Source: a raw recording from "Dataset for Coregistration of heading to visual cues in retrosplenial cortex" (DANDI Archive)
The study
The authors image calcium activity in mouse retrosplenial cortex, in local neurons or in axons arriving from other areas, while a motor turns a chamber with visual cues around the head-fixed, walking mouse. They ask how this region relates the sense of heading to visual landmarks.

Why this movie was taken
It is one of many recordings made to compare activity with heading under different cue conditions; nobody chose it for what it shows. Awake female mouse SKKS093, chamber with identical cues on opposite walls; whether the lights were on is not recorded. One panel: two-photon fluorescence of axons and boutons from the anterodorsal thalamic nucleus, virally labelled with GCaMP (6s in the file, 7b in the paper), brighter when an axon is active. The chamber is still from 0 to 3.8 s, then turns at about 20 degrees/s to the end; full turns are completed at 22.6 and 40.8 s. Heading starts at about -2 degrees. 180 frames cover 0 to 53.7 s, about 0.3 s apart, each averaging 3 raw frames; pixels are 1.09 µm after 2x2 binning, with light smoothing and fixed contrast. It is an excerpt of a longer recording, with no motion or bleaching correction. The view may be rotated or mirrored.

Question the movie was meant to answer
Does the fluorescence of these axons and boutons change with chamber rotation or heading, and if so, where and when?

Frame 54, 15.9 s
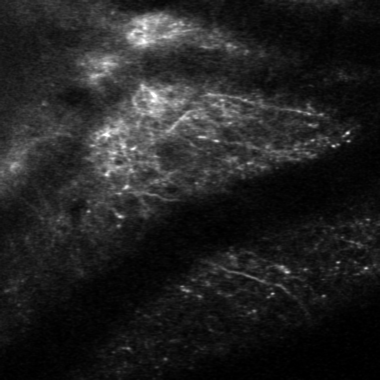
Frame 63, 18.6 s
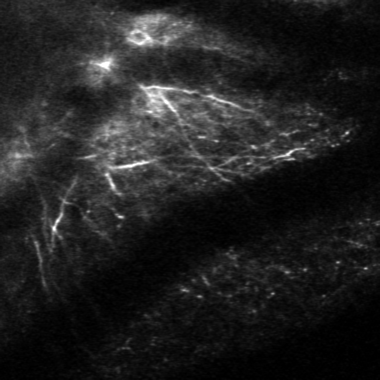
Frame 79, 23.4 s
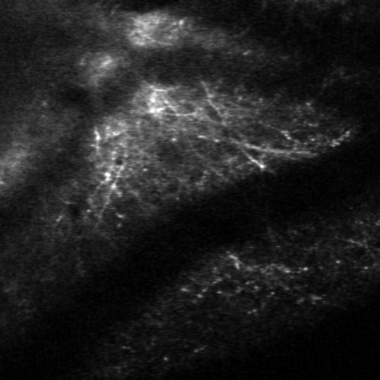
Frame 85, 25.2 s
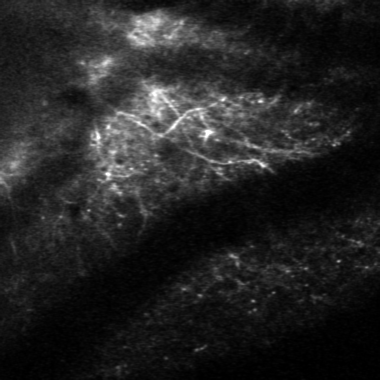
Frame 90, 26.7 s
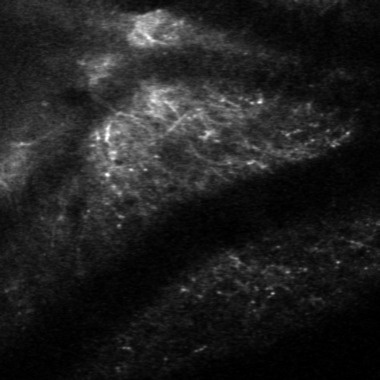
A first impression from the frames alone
Axon pattern becomes repeatable at one chamber turn only after about the first half-turn. Frames and notes: the upper-margin axon recurs near 282 degrees on turns one and two, and an oblique and an outer-mesh fibre (11-18 degrees) and a parallel group (100-135 degrees) recur on turns two and three. The last groups were absent at those angles on turn one. Known: anterodorsal axons carry head-direction signals that landmarks can anchor. Inference: the head-direction network may have locked onto the turning cues only after some exposure, although head-fixed turning gives little vestibular input. Against this, the mid-mesh bouton pair becomes steadily visible at about the same time (near 15 s), so a lasting small focal shift could also make later frames resemble each other. Posture locked to chamber angle is another alternative.

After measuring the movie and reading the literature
A few compass axons repeat each turn, late
In one mouse, three groups of thalamic "compass" axons (8 of 54 axons counted) lit up again one full chamber turn later and had not done so at the same angle in the first half-turn, but a stricter test does not show that the whole population switched to repeating.

What cannot be claimed comes first. A population-wide switch from unrepeatable to repeatable activity is not established. When each axon's events are rotated in time, the late one-turn pairs number 16 against 13.7 expected (p=0.24). Without the 8 of 54 axons in the named groups there are 6 against 7.7, and moving the early/late boundary from 200 to 240 degrees of turning changes the counts from 7/16 to 11/12. The light log, earlier repeats and running data needed to test a cause are not in the clip.

What is seen: axons from the anterodorsal thalamus should report heading, and three groups behave that way in later turns. An upper-margin axon lights at 19 and 37 s, an oblique fibre at 23.5 and 42 s, a parallel group at 29.5 and 47.4 s, each pair one turn apart. The oblique and parallel groups were silent at those angles in turn 1, and indeed throughout the first 22 s. Frame similarity favours a one-turn lag at 16-25 and 28-31 s and other lags before 16 s, with a failure at 25-28 s. Shuffling events between axons supports late repetition at nine thresholds (p 0-0.025) and an early-late contrast (p 0.005-0.04, uncorrected). So some late repetition is real, and ordinary: the paper reports single-peaked heading tuning of these axons.

Why the first half-turn differs is untested. Unreliable firing sampled over fewer than three turns is the simplest account. A transient focal or movement-onset change is possible: position and sharpness step when turning starts, and early-active axons seldom return. Yet on quiet pixels only 5.4-9 s stands slightly apart, and 9-13 s matches later windows, so focus does not easily explain the parallel group's silence at 10.8 s. Re-anchoring after a rest would be a case of resets already described in thalamic head-direction cells (PMC10060160). But an offset compass should fire the same axons at other angles, and the tempting 220-degree match rests mainly on one fibre. First-exposure learning is unlikely, since the clip starts about 246 s into the recording and probably in the third repeat (inference).

The transition appears in none of 4 other ADN movies, two of which have too few axons to test it. The claim kept is narrow: in one clip of one mouse, three groups of axons repeat once at one turn late in the clip and not at that angle early. Binning and averaging cannot make such a repeat; the short excerpt could make the apparent switch.

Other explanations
1. Transient focal shift or movement-onset state when turning starts (about 25%). For: about 1 px lateral step and near-doubled sharpness at 4-6 s; 19 axons peaking at 5-15 s reappear in only 0.21-0.26 of cases after 25 s; dark texture early-late 0.56, still-late 0.61, late-late 0.67. Against: coarse structure r>=0.99; on quiet pixels only 5.4-9 s is slightly apart (0.76-0.80 with windows after 18 s), while 9-13 s matches later windows at 0.82-0.84, close to late-late 0.83-0.88, yet the parallel group is silent at 10.8 s in that matching plane.
2. Re-anchoring of an offset compass after the rest (about 20%). For: lights, if switched, change in rests, and the clip starts in a rest; best lags before 16 s are 200-300 degrees. Against: a rigid offset should make the oblique and parallel groups fire at another angle of turn 1, and they do not in 22 s; one fibre drives the 220-degree match; light state unknown, so the key test cannot be run.
3. Posture or motion locked to chamber angle, producing the late recurrence (about 7%). Shift correlation at one-turn lag is 0.28 and 0.37 late, -0.09 and -0.14 early: mildly for it. Running and pupil are unavailable.
4. Learning on first exposure to turning cues (<5%). The clip begins about 246 s into the recording; rotations last 90-120 s, so this is probably repeat 3 (inference).

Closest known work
Nearest opened: PMC10060160 (Ajabi 2023). Same: calcium imaging of mouse thalamic head-direction cells, drift in darkness and continuous resets, fast or slow, assessed 5 s after a cue returns. Differs: known light and cue switches and decoded offset, not chamber rotation of a head-fixed mouse or axons in RSC. Left as new: only the possibility of such settling in this preparation, which is not shown here.
PMC10082791 (source; opened): same preparation, tuning averaged over turns; covers the late recurrence.
PMC9770022 (opened): rat ADN cells during head-fixed rotation, light or dark; angular velocity underestimated at rotation start; there the head itself moves.
PMC10932540 and PMC9485117 (not opened; abstract openings): ADN-RSC synchrony; darkness impairs ADN tuning in sighted mice.

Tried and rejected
Tests the claim needs: (a) one-turn excess concentrated late, run, not significant under the within-axon null; (b) not carried by the named groups alone, run, failed; (c) robust to the split, run, failed (all); (d) plane stability, run, only a small difference at 5.4-9 s; (e) light log, earlier repeats, running and pupil, cannot be run. The between-axon shuffle and the within-axon null disagree: the first tests which axons repeat at 360 degrees, the second when; the switch needs both. NMF tiled time and was discarded (a check failed on an option). A coherent 220-degree offset was rejected. Mean intensity has no steady decline. Averaging, smoothing and 0.3 s sampling cannot create a repeat 18 s later; the excerpt, which holds fewer than three turns and starts at a rest, could create an apparent switch, and one plane can hide axons.

